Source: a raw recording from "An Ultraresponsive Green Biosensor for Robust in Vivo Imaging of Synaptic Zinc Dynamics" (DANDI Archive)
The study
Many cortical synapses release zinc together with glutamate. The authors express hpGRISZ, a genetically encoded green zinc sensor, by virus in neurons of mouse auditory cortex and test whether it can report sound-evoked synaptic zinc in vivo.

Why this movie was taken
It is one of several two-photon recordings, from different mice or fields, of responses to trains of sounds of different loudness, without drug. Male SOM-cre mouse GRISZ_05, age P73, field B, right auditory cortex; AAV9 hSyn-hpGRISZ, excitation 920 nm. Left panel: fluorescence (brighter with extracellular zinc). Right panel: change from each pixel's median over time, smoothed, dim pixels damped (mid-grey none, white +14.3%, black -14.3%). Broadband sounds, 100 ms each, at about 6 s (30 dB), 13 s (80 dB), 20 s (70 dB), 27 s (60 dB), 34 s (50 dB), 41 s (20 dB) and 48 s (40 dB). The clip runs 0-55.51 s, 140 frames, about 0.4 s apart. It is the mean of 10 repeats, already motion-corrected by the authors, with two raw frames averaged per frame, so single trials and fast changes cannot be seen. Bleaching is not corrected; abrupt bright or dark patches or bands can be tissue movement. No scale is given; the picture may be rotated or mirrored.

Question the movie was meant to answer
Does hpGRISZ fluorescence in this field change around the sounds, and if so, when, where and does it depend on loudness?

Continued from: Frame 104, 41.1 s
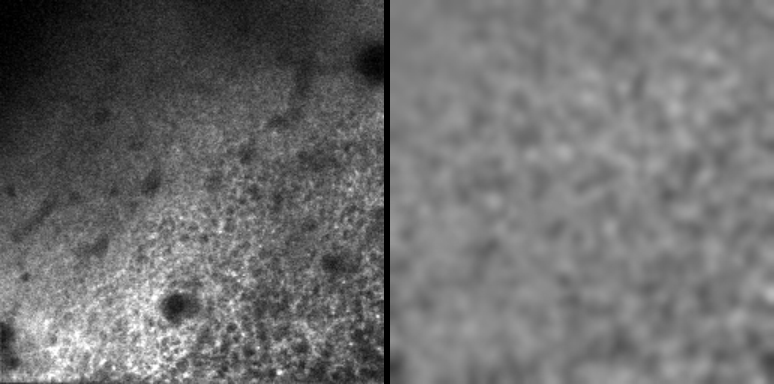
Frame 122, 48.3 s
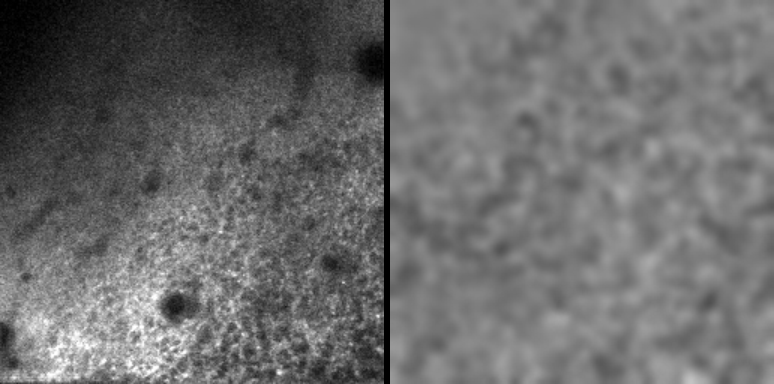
The cortex stays close to rest for about seven seconds after the 20 dB sound, with neither an abrupt displacement nor an obvious zinc rise in any frame. The slow response left open at 41.1 s therefore does not appear. From about 41.5 to 42.7 s the tissue beside the round vessel is 1 to 2% darker and the dim neuropil about 1 to 2% lighter, a weak version of the tilt that followed the 30 dB sound. It is the wrong direction for zinc release in the sensor-rich mesh, and has mostly levelled by 44.7 s. Cell-body shadows and vessels hold their places, so movement is unlikely to be hiding a large response, brief or sustained. A sound this faint may recruit too few zinc-releasing synapses to detect.

At 48.3 s, just after the 40 dB sound, the dim neuropil is perhaps slightly darker, but the mesh shows no clear, coordinated change. This could be noise or the start of a small shift. It is too early to judge zinc release, and 47.1 s serves as the quiet reference.

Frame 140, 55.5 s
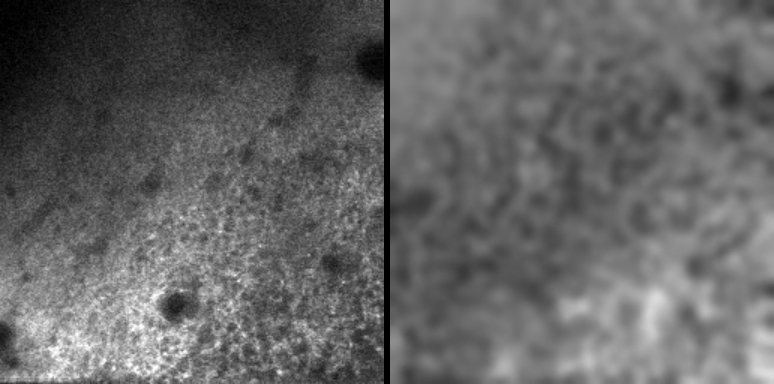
The mouse probably twitches briefly to the 40 dB sound too. At 48.7 s the brightest band and nearby dim neuropil darken by about 2% while the cell-rich side brightens patchily. The change starts along a straight line partway through the scan, as at 80 dB, and the cells and vessels slip slightly in the same direction as for the louder sounds. It is over by 49.1 s. It comes about 0.7 s after the listed sound time, later than at the louder sounds, but that time is approximate. The cortex then rests until 54.7 s with cell bodies crisp, and no obvious zinc rise follows.

At 55.1 s, and more strongly at 55.5 s as the recording ends, the dim neuropil and the brightest band darken by 3 to 4% while the cell-rich mesh brightens in patches and cell-body shadows soften. This repeats the shallower-plane shift seen at 18.4 s, and zinc release alone would not darken the sensor-rich band. No sound is listed here, so the mouse probably moved spontaneously.

Across the movie, abrupt shifts accompany the 80, 70, 60, 50 and 40 dB sounds, broadly larger with loudness, and none follows 30 or 20 dB. Similar darkening and brightening also occurs without sound. That suggests sounds provoke movement; it does not establish loudness-dependent zinc release. Small zinc signals remain possible and would need measured traces with movement excluded.

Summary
Cortical neurons display hpGRISZ on their surface, so zinc released with glutamate should brighten the neuropil around the dark cell bodies. Here brain movement accounts for most of the visible change. The tissue was probably imaged in a tilted plane, so small depth shifts dim the superficial, smooth neuropil and often the brightest band beside it, while the cell-rich corner and the tissue beside the round vessel brighten.

The 30 dB sound (6 s) evoked no abrupt response, only a 1 to 3% tilt of opposite sense until about 11.6 s. At 80 dB (13.2 s) the tissue shifted abruptly, settling by 14.8 s. It moved again at 70 dB (20.0-20.4 s, settled by 22.0 s), briefly at 60 dB (27.2 s, nearly settled by 27.6 s), more weakly at 50 dB (34.3 s, uneven until about 36 s) and for one frame at 40 dB (48.7 s). The 20 dB sound evoked nothing abrupt. Similar shallower-plane shifts came before or without listed sounds (18.0-20 s, 33.1, 39.9, 55.1-55.5 s), and deeper-looking ones at 6-11.6, 15.2-17.6 and 29.2 s. Between them the neuropil returned near its median, with no obvious lasting zinc rise.

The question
The movie answers partly. Fluorescence changes abruptly around the 80, 70, 60, 50 and 40 dB sounds (13.2, 20.4, 27.2, 34.3, 48.7 s) and not after 30 or 20 dB. The spatial spread of the change was about 10, 6 and 5% at 80, 70 and 60 dB and about 2.5 to 3% at 50 and 40 dB, against about 1.5% at rest. The frames catch different phases of each movement, so these sizes are only roughly comparable. It is a mixture of darkening and brightening: at 80 dB part of the most sensor-rich band darkens as much as the dim neuropil, opposite to zinc release. Vessels and cells shift too, and similar patterns occur without sound (18.4, 55.5 s), so this is probably mostly movement. Settled frames (14.8, 22.0, 27.6-28.8, 49.1 s onward) show no obvious zinc rise; the field mean differs from before the sound by no more than about 0.2% after 80, 60 and 40 dB, close to its resting variation. A signal that small, or one hidden in the movement, cannot be excluded. In a wide-field recording from another mouse, the rise at its most responsive spot peaks near 0.6% about 0.7 s after the sound and about half as high after zinc chelation, so the sought signal may be far smaller than these movements. The loudness dependence here cannot be assigned to zinc; traces with movement excluded are needed.

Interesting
1. Sound may evoke a graded, startle-like twitch with a threshold between 30 and 40 dB. A second field in this mouse also shifts after 80, 70, 60, 50 and 40 dB but not abruptly after 30 or 20 dB, and the late response at 40 dB, after none at 20 dB, argues against simple habituation. In other mice, tones down to 50 dB evoke whisker twitches that do not habituate over a session (PMC13326863). I am fairly confident of the movement, less so of the threshold, because the 50 and 40 dB shifts are no larger than some spontaneous ones. Randomised loudness with face video would test it.

2. Sound-evoked and spontaneous movements may differ. Cells and vessels slip slightly in one direction with the five louder sounds, but hardly or oppositely at 18.4 and 55.5 s. The slips are a fraction of a pixel, so confidence is low to moderate. Anticipation of the regular 7 s rhythm could explain shifts at 33.1, 39.9 and 55.1 s, but the second field shows no matching abrupt shift at 39.9 or 55.1 s. Single trials with jittered intervals would test both ideas.

3. The cell-rich neuropil dims for seconds after several sounds (6-11.6, 15.2-17.6, 29.2 s) while the superficial neuropil brightens. This could be a postural rebound. Vessel dilation absorbing light is also possible, since the round vessel's dark profile was about 7% larger at 16.0 and 29.2 s, but it would not brighten the superficial tissue. Confidence is low. Imaging a zinc-insensitive fluorophore and vessel diameter together would distinguish these.

